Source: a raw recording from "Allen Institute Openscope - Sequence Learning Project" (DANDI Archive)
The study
Head-fixed mice on a running wheel passively watch three 2 s greyscale natural movie clips (A, B, C) while two-photon microscopy images four visual cortical areas at two depths each. Random-order sessions come before and after training on the fixed sequence A-B-C.

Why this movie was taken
It is one of many recordings in the collection, not chosen for what it shows. Awake female mouse 687158 (133 days, Cux2-CreERT2;Camk2a-tTA;Ai93(TITL-GCaMP6f)) has 3 earlier training sessions on record; this is about 1 min into a random-order session. Area LM, 264 µm deep. GCaMP6f in upper-layer excitatory neurons brightens when a cell fires. Left: fluorescence. Right: same field as dF/F against each pixel's median in this clip, black 0% to white +111%; only increases show, and flickering speckle is noise. 142 frames over 59.32 s, about 0.42 s apart, each averaging 4 raw frames; 1.16 µm per pixel. Motion-corrected by the authors, cropped, shrunk and smoothed; no bleaching correction. Clips and grey screens follow back to back, 2 s each; grey starts at 0.7, 10.8, 14.8, 26.8, 28.8, 30.8, 38.8, 42.8 and 56.8 s. Mean running speed per 3 s varies from 0 to 41 cm/s, lowest around 24-30 s.

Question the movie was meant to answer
Which LM neurons change their activity, when, and does this relate to the clips, the grey screen or running?

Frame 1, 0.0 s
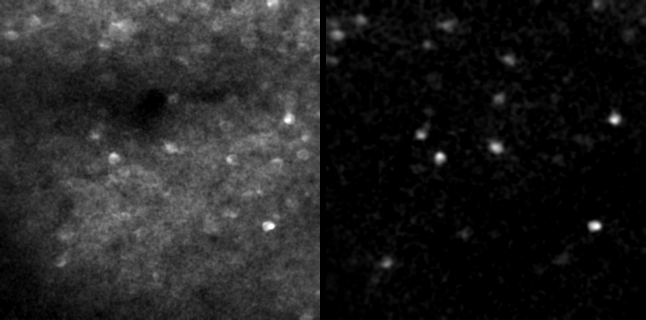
These are excitatory neurons of the upper layers in area LM, a higher visual area that receives much of its drive from V1. Spikes open voltage-gated calcium channels, and GCaMP6f reports the calcium that enters the soma. From other work, the signal rises within tens of milliseconds and decays over a few hundred, so at 0.4 s per frame each transient represents a burst or summed spikes rather than single ones. Between the somata, dendrites and axons contribute a diffuse neuropil glow. The dark hole and band crossing the tissue are probably a blood vessel and its shadow, which contain no indicator. The recording asks whether individual cells follow the clips, the grey screen or running, in a mouse that has seen the A-B-C sequence in training.

A clip is still playing, with grey due at 0.7 s, and a sparse set of cells is active. About five somata stand well above their own medians, the strongest in the lower right, with several weaker ones, mostly beyond the vessel. Most of the tissue stays near baseline, as is typical of upper-layer cortex. These cells may be responding to the clip, but one frame cannot separate that from running-related or spontaneous firing.

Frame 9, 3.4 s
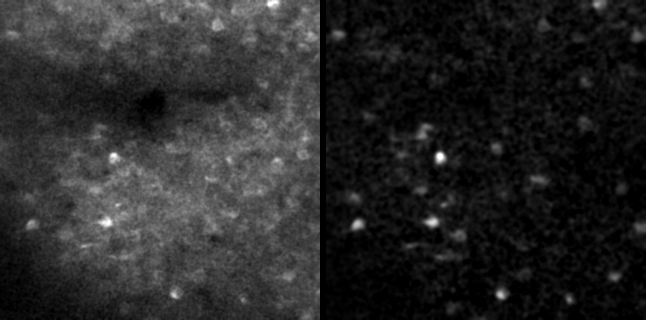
The active set in LM turns over as the clip gives way to grey and then to a new clip. The strong lower-right cell is already fading by 0.4 s and is near baseline by 0.8 s, and the lower-left cell that peaked just before the switch falls by 1.3 s. Lost clip drive and calcium clearance would explain both, although the first decline seems to begin before the switch.

Grey does not silence the area. The bright cell below the vessel drops to about a third of its peak signal at 0.8 s, then surges to the top of the scale by 1.7 s and stays there into the clip, so it fired anew in grey. A soma at the upper-left edge doubles its signal over the same interval, and one at the lower edge climbs through grey and persists into the clip. Offset responses or running-related firing could produce these rises.

After clip onset at 2.7 s, new somata light up in the lower left, and the neuropil signal rises by roughly 10% across the field, consistent with returning visual input, though running also speeds up around 3 s. Thin streaks in the lower left may be active dendrites, or somata distorted by brief motion. One transition cannot establish tuning.

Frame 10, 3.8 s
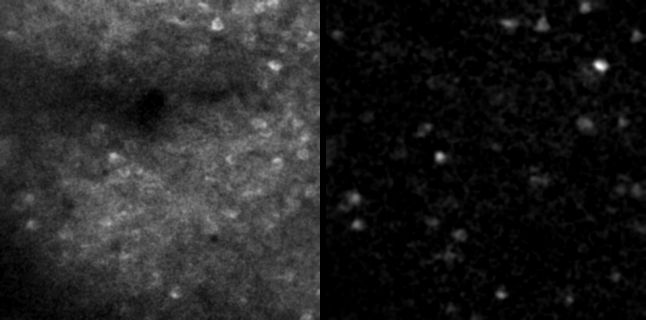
About a second into the clip, activity in LM passes from one small group of neurons to another. The lower-left soma that was bright at 3.4 s falls almost to its median within one frame, fast enough for GCaMP6f after a short burst. Over the same interval a soma right of the vessel band goes from near baseline to the strongest in the field, and two at the upper edge and several weaker ones along the right side brighten. Such staggered firing would fit neurons driven by different moments of the movie, though a change in running or spontaneous firing could also produce it.

The cell below the vessel and the lower-edge cell dim but stay active, probably as calcium clears after earlier firing. The streaks vanish and the broad neuropil rise subsides, so both were brief; an onset response could explain the neuropil, but slight tissue motion now seems more likely for the streaks.

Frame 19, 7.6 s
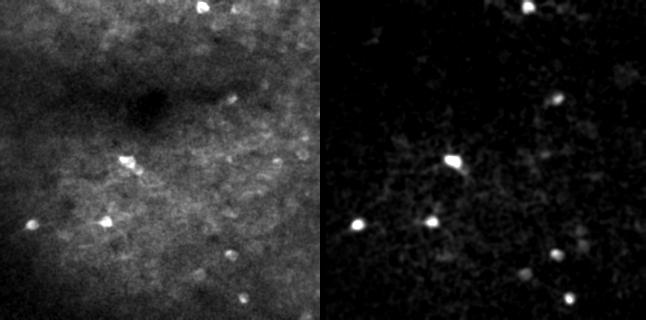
LM runs through a succession of small ensembles as three clips follow one another without grey, new ones starting at about 4.7 and 6.7 s. Late in the first, two neighbouring somata right of centre flare at 4.2 s and are nearly dark by 5.0 s, when a different set near the upper edge and right of the vessel is active. Activity then thins, leaving mainly one lower-right cell, whose calcium falls from 5.9 to 6.7 s.

By about 0.8 s into the newest clip, seven or so somata stand out, several at or near the top of the dF/F scale. The lower-right cell has brightened again, so it fired anew. This clip is a repeat of the one from 2.7 s (clip C), and two lower-left somata that were bright about 0.7 s into that first showing are bright again at the same moment, after a silence between. Clip-locked firing is therefore plausible for these two, on two showings. The brightest cell lies beside, and is probably not, the earlier one below the vessel; it did not fire in the first showing, nor did the top-edge cell.

Continuous visual input therefore did not sustain one population, and even a repeated clip recruited it only in part. Running could set the overall gain.

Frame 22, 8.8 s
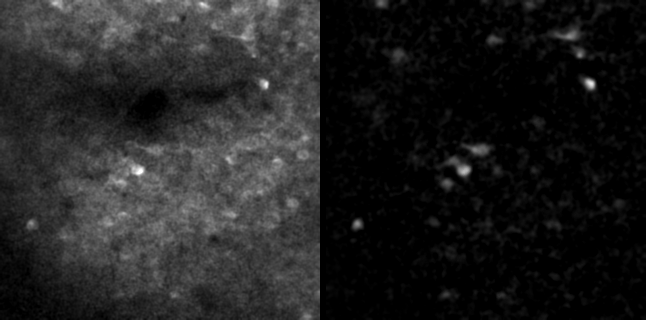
The ensemble from the middle of the clip winds down and other LM neurons fire before the clip ends at about 8.7 s, so the turnover begins without any stimulus switch. Two lower-right somata fade mostly by 8.0 s, while the brightest cell below the vessel holds until then and dims over the next 0.8 s. The lower-left cell outlasts most of the others, probably through extra spikes rather than slow clearance alone.

As these decline, a soma beyond the right end of the vessel band peaks at 8.4 s, and the cell touching the earlier brightest one takes over by 8.8 s. Their opposite time courses support two separate neurons. Tapered signals near them and near the upper edge persist over two frames while somata stay round, so these are probably dendrites or partly in-plane cells rather than motion.

This order would fit selectivity for successive movie moments, although running or spontaneous firing remains possible. The next clip has only just begun, too recently to explain most of this activity.

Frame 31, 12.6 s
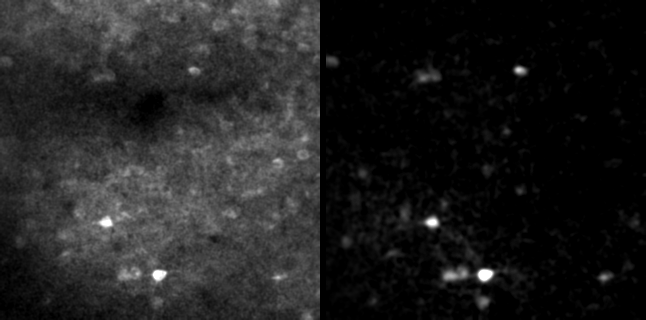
LM becomes quieter during the clip that began at about 8.7 s, then a new sequence of neurons fires during the grey screen from 10.8 s. By 10.1 s most of the previous ensemble has faded and the diffuse signal is about 10% below its usual level, so the clip drives little here. The tapered signal below the vessel persists and rounds up by 10.9 s, so it now looks more like a soma, perhaps with a proximal process, than an isolated dendrite.

A lower-field soma rises at 10.1 s, late in the clip, and is dark by 10.9 s, when a different one about 45 µm away takes over and stays lit until 11.8 s. The first therefore stops at the switch, and the second starts around it, compatible with an offset response.

Later in grey, different somata peak at 11.4 and 11.8 s. By 12.6 s two lower-field neurons, near or below half scale at 11.8 s, are the brightest, probably from strong bursts, with weaker activity beside one. A soma above the vessel strengthens over the same interval. These events come too late for a simple offset response. Recurrent input, running or arousal could drive them; an onset response is unlikely, because the next clip is due only at about 12.8 s.

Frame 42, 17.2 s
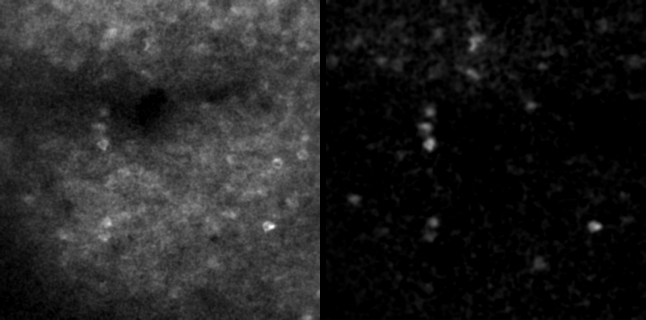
LM nearly falls silent around the second switch to grey, then recruits a new ensemble while the screen stays grey. During the clip from about 12.8 s, a far-left soma rises at 13.0 s and stays saturated from 13.5 to 13.9 s, while one lower-field cell carries over from grey. Both fade by 15.1 s, but the population has already thinned by 14.3 s, so clip offset alone did not quiet it.

By 15.6 s several somata and the lower-left neuropil brighten together, suggesting shared input, perhaps delayed offset drive or arousal. One lower-left soma stands out: it was among the brightest late in the previous grey, nearly dark by 13.5 s in the next clip, and peaks again at 16.4 s, late in this grey. It drops after the clip starts at about 16.8 s. That looks like grey preference, but the same cell was saturated during the clip at 7.6 s and bright in one at 3.4 s, so it is not selective for grey; its firing must depend on something else as well. Its former partner did not return.

Around the clip change, three stacked somata below the vessel and a lower-right cell are lit at 17.2 s, the lowest of the stack having already peaked by 16.8 s.

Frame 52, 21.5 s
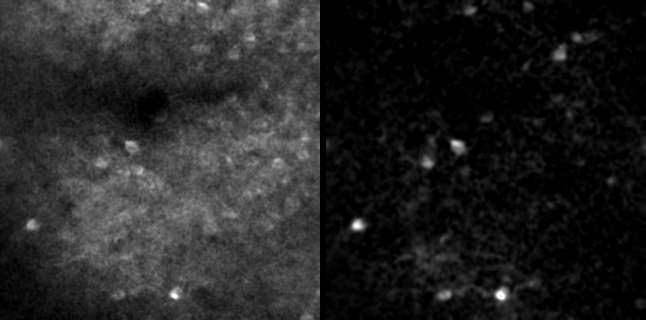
LM keeps recruiting new ensembles through uninterrupted clips, with firing that shifts between scattered and concentrated in a few strongly bursting cells. About 0.9 s into the clip, at 17.7 s, a neuron right of centre jumps from its median to near the top of the scale and its dendrites light up, radiating from the soma; both lose roughly half their signal by 18.1 s. An adjacent cell and a central soma are active then, while the stacked somata fade. The central soma is quiet again by 18.5 s, while the right-of-centre cell lasts to 18.9 s.

Around the clip change at about 18.8 s, an upper-right soma saturates for a single frame and somata above the vessel brighten, timing that would fit an onset response. By 19.4 s activity is weak again. At 19.8 s, about 1 s into the clip, a soma below the vessel and one at the top edge reach the top of the scale, probably from intense bursts, with faint processes beside the first. With a weaker right-edge cell, they remain visible at 20.6 s.

About 0.7 s into the next clip, different somata fire in the lower field and below the vessel, and the lower-left neuropil rises by about 15%, more than elsewhere. It stayed quiet at 19.4 s, so a clip change alone does not reliably drive it. This clip is C again, and the left-edge soma also fired at this moment in C at 3.4 and 7.6 s, so content may contribute.

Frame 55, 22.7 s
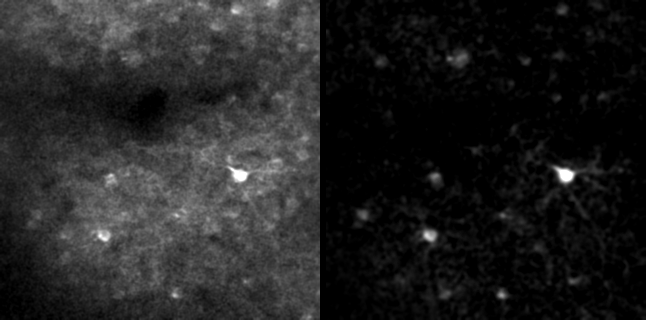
The ensemble recruited early in this clip winds down, then one LM neuron fires what is probably a high-frequency burst just before the clip ends at about 22.8 s. Most somata bright at 21.5 s have dimmed by 22.3 s, and the lower-left neuropil subsides too. The bottom-edge cell fades more slowly, probably sustained by further spikes.

By 22.7 s a neuron right of centre, near its median one frame earlier, exceeds the top of the dF/F scale. It is the cell that burst at 17.7 s, in a different clip and at a different moment, so clip content alone is a poor explanation. Its proximal dendrites light up again, radiating from the soma as fine branches. Spikes travelling back into the dendrites could open calcium channels there; strong synaptic input or a local dendritic spike might add calcium. These branches belong to an intact, sharply outlined cell, so motion is an unlikely explanation.

A lower-left soma brightens in the same frame, and a weaker one does so above the vessel. This coincidence could reflect late clip content, shared input or chance; onset of the next clip is an unlikely cause so early.

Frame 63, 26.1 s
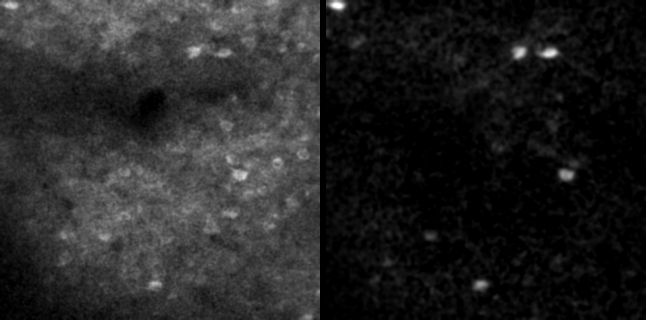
An unusually persistent ensemble dominates LM through the clip from about 22.8 s, then breaks up early in the next clip, which starts at about 24.8 s. The bursting neuron stays above the top of the scale into that clip, until 25.2 s, so it probably kept firing across the change, although saturation hides any early decline. Its dendrites are no longer distinct by 24.4 s while the soma remains bright; thin processes generally clear calcium faster than cell bodies. The lower-left soma stays saturated from 23.1 to 24.4 s, two neighbours are strong by 24.0 s, and a soma below the vessel saturates from 23.6 to 24.0 s, with a lit process. A partly ring-shaped signal beside the burster at 24.4 s is probably an adjacent neuron.

A lower-field soma bursts by 25.2 s, compatible with an onset response, and is fading by 25.7 s, when most of the earlier group has dimmed sharply. A soma beyond the vessel builds from 25.2 s, and one beside it and another in the far upper-left corner are strong by 26.1 s, before grey begins. The clip change could explain this turnover, but running has also just stopped, so reduced locomotor gain may contribute to the thinner population.

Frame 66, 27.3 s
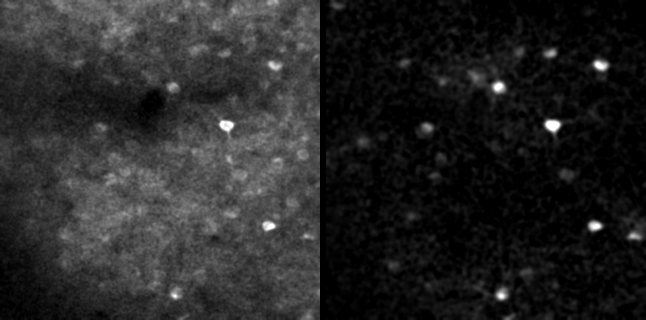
LM neurons recruit a new ensemble across the switch to grey at 26.8 s, but its strongest member bursts before the switch. By 26.5 s a lower-right soma near its median one frame earlier exceeds the top of the scale, and its dendrites light up, as in the burster at 22.7 s. They fade mostly by 26.9 s, again sooner than the soma, which dims only slightly by 27.3 s. The diffuse signal also rises across the field in the same frame, to about 10% above its usual level and most beyond the vessel, so a shared input probably arrives late in this clip.

A second neuron right of centre, nearer the vessel than the one that burst at 22.7 s, instead ramps from weak at 26.5 s to saturation at 27.3 s, with a short proximal process visible, so its firing probably builds through the switch rather than being triggered by it. Somata beside the vessel, at the upper right and at the lower edge brighten most about half a second into grey, which would fit offset responses or spontaneous firing. Meanwhile the far upper-left cell and most others active at 26.1 s fade.

These bursts come while the mouse stands nearly still, so low locomotion does not prevent strong firing; this weakens reduced locomotor gain as the explanation for the earlier quieting.

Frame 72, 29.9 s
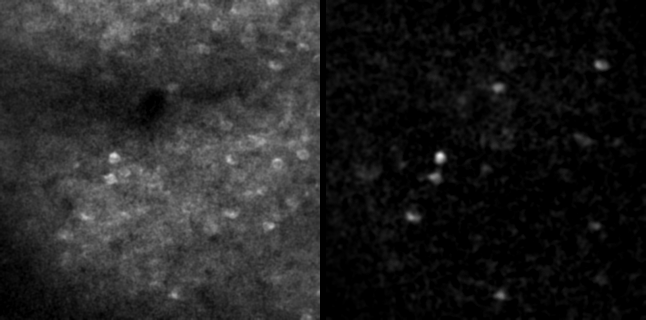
With the screen grey throughout, LM settles into a small, slowly changing ensemble instead of falling silent. The neuron right of centre drops from saturation to moderate by 27.8 s and is faint by 28.2 s, and the lower-right burster follows a similar course, so both probably stopped bursting and cleared their calcium. The vessel-side and upper-right somata stay strong until about 28.6 s, then fade gradually. That is longer than GCaMP6f decay alone should allow, so they probably kept firing; sustained grey-period activity now fits them better than a brief offset response.

Two neighbouring somata below the vessel join at 27.8 s, dim around 29.0 s and strengthen again by 29.9 s, suggesting renewed spiking, while a lower-left soma builds slowly. A central cell is active only briefly, around 29.0 s.

The second grey period, starting at 28.8 s, brings no visual change, and no population-wide response follows. Recurrent or internally driven input could therefore sustain this turnover, even with running near its lowest.

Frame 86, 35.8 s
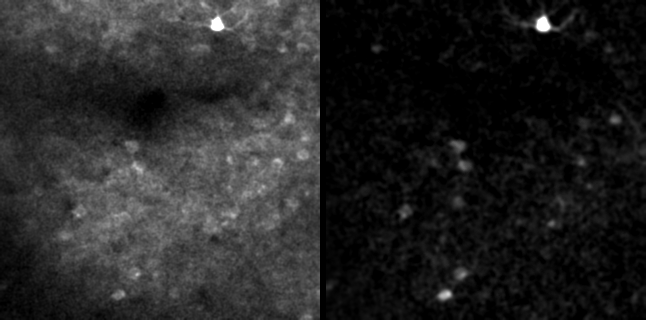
LM bursts strongly in uninterrupted grey, then goes quiet as clips return. By 30.7 s, nearly four seconds into the grey run, two neurons low at 29.9 s exceed the top of the scale, one beyond the vessel and one below it. Both show lit proximal processes, again suggesting dendritic calcium during intense firing. By 32.0 s the processes are gone and the somata moderate. Such late bursts are hard to explain as offset responses. Running, nearly absent since 24 s, resumes in the three seconds from 30 s, so locomotion or arousal could have triggered them, as could purely internal drive.

The upper-right soma that was fading at 29.9 s saturates by 32.0 s, so it fired anew; it stays bright until about 34.1 s, well into the clip from about 32.8 s, and is quiet by 34.9 s, so it does not simply follow grey.

Few others fire during that clip, although the mouse now runs fast, so neither a clip nor running is enough to raise LM's activity. From about 0.5 s into the next clip, a top-edge neuron bursts, with its dendrites radiating by 35.8 s and weaker activity below the vessel and at the lower edge. Clip content could drive this, but no repeat confirms it.

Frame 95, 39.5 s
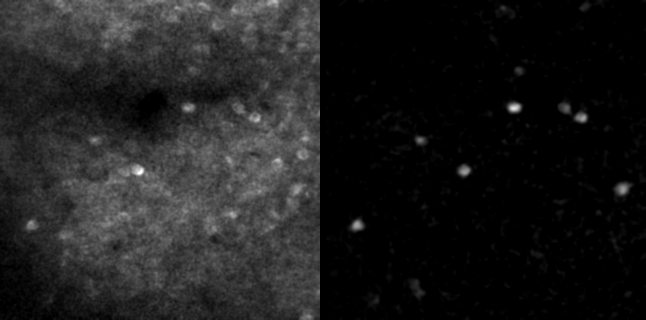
LM passes its activity through a chain of brief bursts across the clip change at about 36.8 s, then settles into a new sparse ensemble in grey. The top-edge burster follows the earlier ones: its dendrites are no longer distinct by 36.2 s, while its soma dims later. A lower-field soma near its median at 36.2 s is bright by 36.6 s, saturates by 37.0 s and decays over more than a second. It was thus rising around or before the switch, so an onset response is doubtful. At 38.3 s a soma above the vessel flares, then dims within one frame.

Around the switch to grey, at 38.7 s, a left-edge and a lower-left soma brighten together with weaker cells and a diffuse rise, suggesting shared input, perhaps late clip content. By 39.5 s the diffuse signal has fallen to below its usual level, as lost visual drive would predict. The left-edge cell persists and the lower-left one is quiet. Other somata near the vessel brighten. The one below it, strong by 39.1 s, lies exactly where the 19.8 s burst occurred during a clip, so grey coincides with its firing here but does not exclusively drive it.

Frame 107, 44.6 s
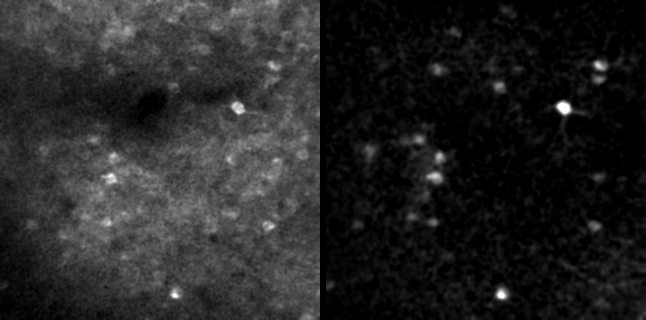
LM's grey-period ensemble intensifies, weakens once a clip returns, and gives way late in the next grey to a broad new one. Two somata below the vessel reach the top of the scale by 40.4 s, then drop sharply by 41.2 s, after the clip starts at about 40.8 s. They and the left-edge cell stay weakly active until 42.1 s, longer than indicator decay explains, so some firing probably continued. The clip recruits few other cells.

Around the return to grey, a soma near the vessel flares at 42.9 s and is dark by 43.8 s. One of the two cells below the vessel brightens again at 43.8 s, but its partner does not, so grey preference is only weakly supported.

By 44.6 s, a neuron beyond the vessel saturates with lit dendrites, suggesting a strong burst; it was weakly active early in the previous grey. A bottom-edge cell, already rising at 43.8 s, is also near the top of the scale, while a cluster below the vessel and faint neuropil join. Shared recurrent input or arousal could drive this; frame averaging close to clip onset leaves a small onset contribution possible.

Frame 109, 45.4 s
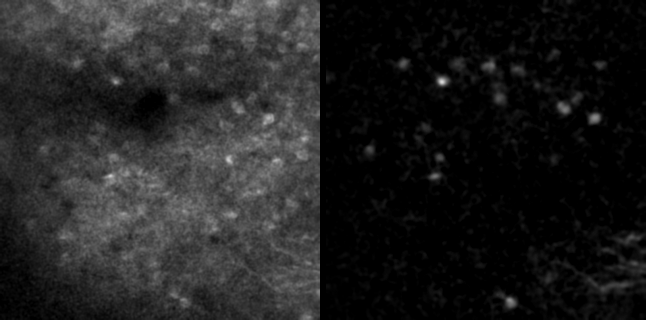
LM hands over from the late-grey ensemble to a different, mostly weaker one as a clip starts at about 44.8 s. The burster beyond the vessel loses its dendritic signal by 45.0 s and its soma falls from saturation to moderate, so its burst probably ended around the switch. The cells below the vessel and at the upper right fade by 45.4 s. Meanwhile a soma above the vessel and another beyond the burster rise from weak at 45.0 s to the strongest in the field by 45.4 s, timing that would fit a visual onset response, though a single transition cannot show it. At the lower edge the earlier active cell dims and a close neighbour takes over.

A spray of fine, branching processes also appears in the lower right without a bright parent soma. It is faint at 44.6 s and much stronger at 45.4 s, while the resting image of the surrounding tissue looks the same as usual. These are therefore probably active dendrites or axons of a cell outside the plane; a change in imaging depth, which should alter the tissue around them too, is less likely.

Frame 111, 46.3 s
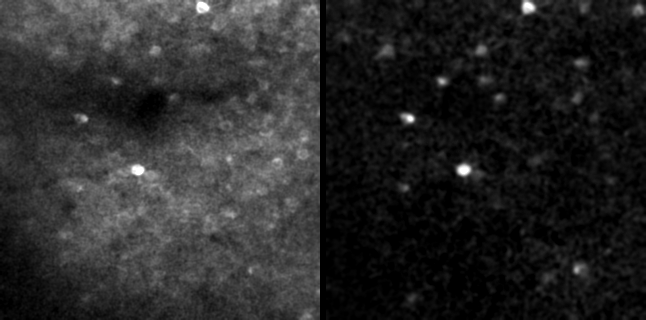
The neurons active early in this LM clip decline, and about 1.5 s in, a few cells fire intensely. The soma beyond the vessel, one of the two candidate onset responders, is near its median by 46.3 s; the one above the vessel holds through 45.9 s and then dims. A cell at the vessel's right margin peaks at 45.9 s.

By 46.3 s a soma below the vessel and one at the top edge jump from near their medians past the top of the scale. A third, left of the vessel, was already rising at 45.9 s, so it fired earlier. The cell below the vessel is not the one active there at 45.9 s, which remains as a faint neighbour.

The same two neurons, to judge by position, burst together at 19.8 s, 1.0 s into the same clip (B); here they are about half a second later in it. They stayed silent in the B showings from 12.8, 24.8 and 40.8 s apart from weak decaying activity below the vessel in the last. Shared drive is likely, but the timing is too loose and too often absent for simple movie-locked firing.

The lower-right processes vanish within one frame, with no detectable movement of the field, as expected of calcium clearing from thin processes.

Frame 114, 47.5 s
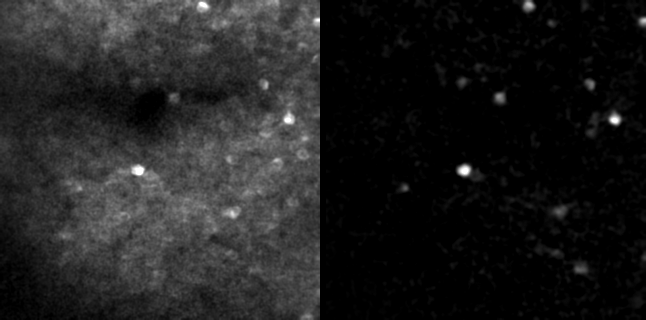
LM carries one intense burst across the clip change at about 46.8 s while most of its earlier partners drop out and a new group forms on the far side of the field. The soma below the vessel stays at or above the top of the scale throughout, longer than GCaMP6f clearance alone should allow, so it probably kept spiking into the new clip. The top-edge cell fades more gradually, and the one left of the vessel is nearly dark by 47.1 s. Such different durations suggest that the earlier coincident firing did not bind these cells into one unit.

About 0.3 s into the clip, a soma beyond the vessel band brightens, compatible with an onset response. A neighbour close to its median at 47.1 s saturates by 47.5 s, probably from a later burst. The cell at the vessel's right margin, which had dimmed, recovers, implying renewed spikes. The diffuse signal declines rather than rises, so this clip change evokes no broad neuropil response.

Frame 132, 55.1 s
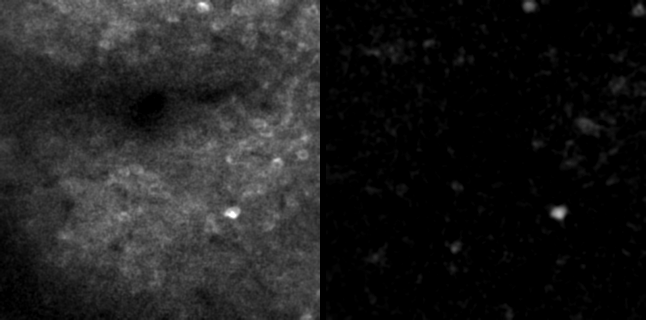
LM thins as one clip plays, fires strongly again, fades through the clips that follow, then reassembles part of an earlier ensemble. The below-vessel burster drops to near its median by 48.4 s and then jumps back to near the top of the scale at 48.8 s, just before the clip change. Its long activity is thus at least two bursts, the second trailing off at moderate strength to about 50.5 s. Two other somata, one beyond the vessel and one below it, brighten with it, suggesting shared input. The cell beyond the vessel that saturated at 47.5 s is dark by then. A bottom-edge soma bursts at 49.6 s and is faint at 51.3 s, as expected of calcium clearance.

At 53.9 s, about 1.1 s into a clip, the population is strong again, with the top-edge and far-right somata active as at 47.5 s. At 54.3 s a lower-right soma saturates with its dendrites radiating. The burster's neighbour is now bright while the burster stays silent, which weakens the suggested below-vessel and top-edge pairing.

The clips from 48.8, 50.8 and 52.8 s are all B, yet each recruits largely different cells, and the 47.5 s group arose in clip A. Repeated content therefore explains little here; recurrent input or arousal may explain more.

By 55.1 s most have faded, but the lower-right cell persists past the clip change at about 54.8 s, so new input did not trigger it.

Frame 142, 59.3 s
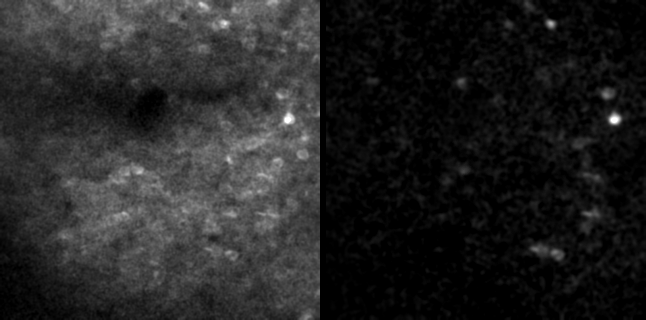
LM replaces its clip ensemble with a different group in grey, then recruits another when a clip returns. The lower-right cell decays steadily and is faint by 56.4 s, as expected once firing slows or stops. About 0.4 s into grey, a soma above the vessel near its median at 56.4 s saturates. It stays bright until 58.1 s, so continued spiking fits better than slow clearance; an offset response may have started it. Others along the vessel's upper side stay active through late grey.

By 59.3 s, about half a second into the clip, most of these have dimmed, and a right-side soma saturates at the position active at 56.0–56.4 s but quiet in grey. This cell may prefer clips. Diffuse signal rises slightly by 58.5 s, perhaps too early for visual drive alone, while stretched lower-right somata at 59.3 s suggest brief motion.

Over this minute, individual cells show possible clip or grey preferences, but LM's population follows neither clips nor grey consistently, and strong bursts occurred even near the lowest running.

